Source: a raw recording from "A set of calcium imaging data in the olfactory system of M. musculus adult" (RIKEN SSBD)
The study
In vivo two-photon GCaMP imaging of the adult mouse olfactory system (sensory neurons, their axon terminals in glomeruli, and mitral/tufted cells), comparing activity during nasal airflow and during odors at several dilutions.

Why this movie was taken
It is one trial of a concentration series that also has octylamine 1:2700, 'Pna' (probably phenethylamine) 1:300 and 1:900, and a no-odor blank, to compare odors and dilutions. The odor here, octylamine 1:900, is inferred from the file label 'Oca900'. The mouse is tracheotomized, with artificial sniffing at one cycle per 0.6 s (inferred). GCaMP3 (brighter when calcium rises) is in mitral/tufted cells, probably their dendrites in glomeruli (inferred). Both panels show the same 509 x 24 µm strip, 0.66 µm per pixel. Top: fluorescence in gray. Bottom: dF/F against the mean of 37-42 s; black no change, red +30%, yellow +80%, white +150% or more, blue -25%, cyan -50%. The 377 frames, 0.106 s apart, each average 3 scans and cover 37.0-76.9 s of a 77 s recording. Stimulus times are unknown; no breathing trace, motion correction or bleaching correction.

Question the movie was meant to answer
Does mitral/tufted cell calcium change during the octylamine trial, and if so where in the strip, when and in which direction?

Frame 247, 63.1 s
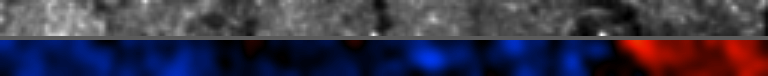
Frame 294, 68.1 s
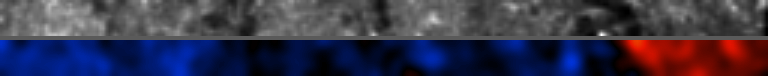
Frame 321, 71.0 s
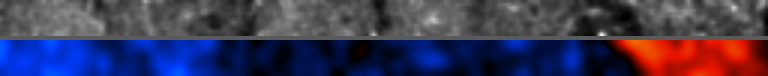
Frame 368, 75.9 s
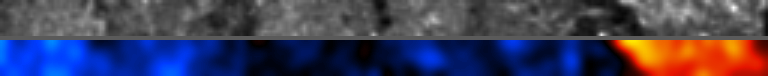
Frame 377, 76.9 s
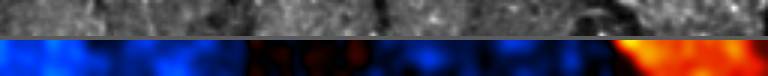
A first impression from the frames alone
Dendrites are re-excited when sniffing appears to stop, about 8 s after the main response collapsed. Frames: GCaMP3 sits near 15% above baseline until about 70.3 s, starts climbing within about 0.2 s of the last sniff pulse, and reaches about 42% over 2-5 s with no 0.60 s rhythm, while airflow-driven neuropil falls. According to the earlier notes, the 1:2700 trial repeats this and the no-odor and Pna trials do not. Knowledge: calcium left over from the response can only decay, so a rise needs new entry. Inference: a sticky amine held in mucus may drive the receptor harder once clean sniffs stop diluting it, so airflow would terminate odor input as well as deliver it. Alternatively, the loss of airflow-driven activity in other glomeruli may disinhibit these dendrites. A third possibility is odor leaking or diffusing passively when the valves or pump switch.

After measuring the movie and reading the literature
After octylamine, stopping sniffing re-excites one glomerulus
In both octylamine trials of one mouse, the odor-responsive patch of the olfactory bulb brightened again when artificial sniffing apparently stopped about 8 s after the main response collapsed, while it dimmed at that moment in the three trials without octylamine; why is untested.

What is missing comes first: there is no vapor, airflow or sensory-terminal record, and no trial stops sniffing at another time, so the mechanism is untested. The sniff-by-sniff test of the favored reading succeeded in one octylamine trial and failed in the other.

Octylamine strongly excites one territory at the right of the strip. The response collapses at about 62 s but stays for 8 s at 15% (1:900) or 24% (1:2700) of its peak. At about 70.3 s the 0.6 s rhythm vanishes across the strip and airflow-driven glomeruli fall with time constants near 0.3 s, so artificial sniffing very probably stopped. The octylamine territory then rises to 38-40% of its peak in 2 of 2 octylamine trials, while the same pixels fall in 3 of 3 others. The rise fills the territory, matches the odor map (r = 0.80), and comes without image shift; its sign does not depend on display gamma. Frame averaging cannot create it. The observation is confirmed.

Before the stop, after octylamine 1:2700, the territory dips at 11 of 11 sniffs while its neighbors peak; at its own baseline it dips at 0 of 20, and in the other three trials at 0 of 32. After 1:900 it dips at 5 of 10, with no net effect: the baseline rhythm is lost but not inverted. Restraint by each sniff is therefore seen in one trial only.

Two things are needed: a drive that outlasts the odor, and a restraint that depends on airflow. Retained odor is the simplest source. The Pna-driven glomerulus does not rise, but it has no residual activity and so is a weak control. The restraint could be washout at the mucosa or inhibition from sniff-driven glomeruli. After 1:900, neighbors D and E were already about as quiet at 63-66 s as after the stop while the territory stayed low, so they alone were not responsible there; that argument fails to cover 1:2700, where all measured neighbors fall as the territory rises. The slow rise at 1:900 suits washout; the fast rise and simultaneous dips at 1:2700 suit inhibition, and the dose order suits neither clearly. I favor washout slightly (0.4 against 0.35). A leak at a valve switch cannot be excluded, least of all at 1:900.

The source paper could not be read. The nearest paper opened, PMC6597857, describes incomplete odor clearance and clean-air suppression during artificial inhalation; tonic glutamate, OFF responses and flow effects are also known. What is left as new is a rise of the odor's own territory when airflow stops, in one territory of one mouse, two trials. Imaging sensory terminals while varying the stop time, with a vapor detector at the naris, would decide.

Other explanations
1. Disinhibition: sniff-driven glomeruli inhibit R and their silence releases it; a persistent drive is still needed. For: in Oca2700 dips coincide with A's peaks, the rise is fast (0.47 s), and A-E all fall at the stop, C included (-15 points); dips are larger in the trial whose neighbors are more rhythmic. Against: the D/E comparison and no fall of R as D/E recover, both Oca900 only; blank R falls with airflow, but there it has no residual drive. A, B and unseen glomeruli remain candidates. Likelihood 0.35.
2. New odor leak or a valve/pump switch at 70.4 s. For: octylamine-specific, same clock time in both trials, no stimulus or flow record; in Oca900 nothing sniff-locked precedes the stop. Against: in Oca2700 dips precede the stop for 6 s; R is already above baseline. Likelihood 0.2.
3. Late-phase excitation by each sniff. Against: removing sniffs raises R. Under 0.05.
4. Motion, focus, bleaching, saturation, display or crosstalk. Against: opposite signs in one strip, no shift, map confined to the territory, blank R in phase with A, sign stable under gamma. Under 0.03.
5. Intrinsic persistent or rebound mitral/tufted activity without odor: not excluded as source of the drive; it would still need gating by airflow.

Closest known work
Nearest, PMC6597857 (opened, passages): artificial inhalation with imaging in mouse; small transients after odor are attributed to incomplete odorant clearance from in front of or inside the nose, and clean-air inhalation can suppress some cells phasically. Same: residual odor and inhalation-linked suppression. Left as new: the rise of the odor's own territory when airflow ceases, not in the passages read.
PMC8059884 (opened, passages): glomerular glutamate can be tonic, less inhalation-coupled at high concentration, or slow to return; suppressive mitral/tufted calcium signals nearly always accompany suppressed glutamate; sorption/clearance kinetics suggested. This favors restraint at the input and fits the weak coupling in Oca900. Differs: no airflow stop.
PMC13066794 (opened, passages): long-lasting odor OFF responses anticorrelated with ON. Differs: here the ON territory rises, with airflow loss rather than odor offset.
PMC3027679 (opened, passages): flow rate reshapes mitral/tufted responses, some units are sniff-suppressed, stopping flow abolishes the slow rhythm. Differs: low flow reduces responsiveness.
PMC13116878 (opened, passages): nostril plugging lowers basal activity, opposite sign, matching the blank.
PMC7378796 (opened, passages): inhalation-linked hyperpolarization in putative tufted cells; supports a circuit rival.
PMC6826284 (opened, passages): odor solubility and electro-olfactogram; passages do not address retention after airflow stops.
Matsumoto 2009 (odor-induced persistent discharge of mitral cells): seen only as a reference in a check, not opened.

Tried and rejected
Rejected: motion or focus, saturation (under 0.1% of R pixels at the end, about 3% at the odor peak), bleaching, local hot spots, crosstalk. Averaging: 3 scans per 0.106 s frame (Nyquist about 4.7 Hz) cannot alias or invert a 1.67 Hz rhythm, and the same averaging gives an in-phase R in the blank; black level and gamma change the size but not the sign of the step. The excerpt starts at 37 s and ends at 76.9 s, so earlier events and the end of the rise are unseen. A two-component rise was not preferred in either trial (BIC -433 vs -441 and -389 vs -398). The 1.8-s windows of a check overlap and are replaced by single-sniff counts. Inversion in Oca900 tested and not found. A dose relation (more odor, more restraint) is not seen. D and E as sole inhibitors rejected in Oca900 only.

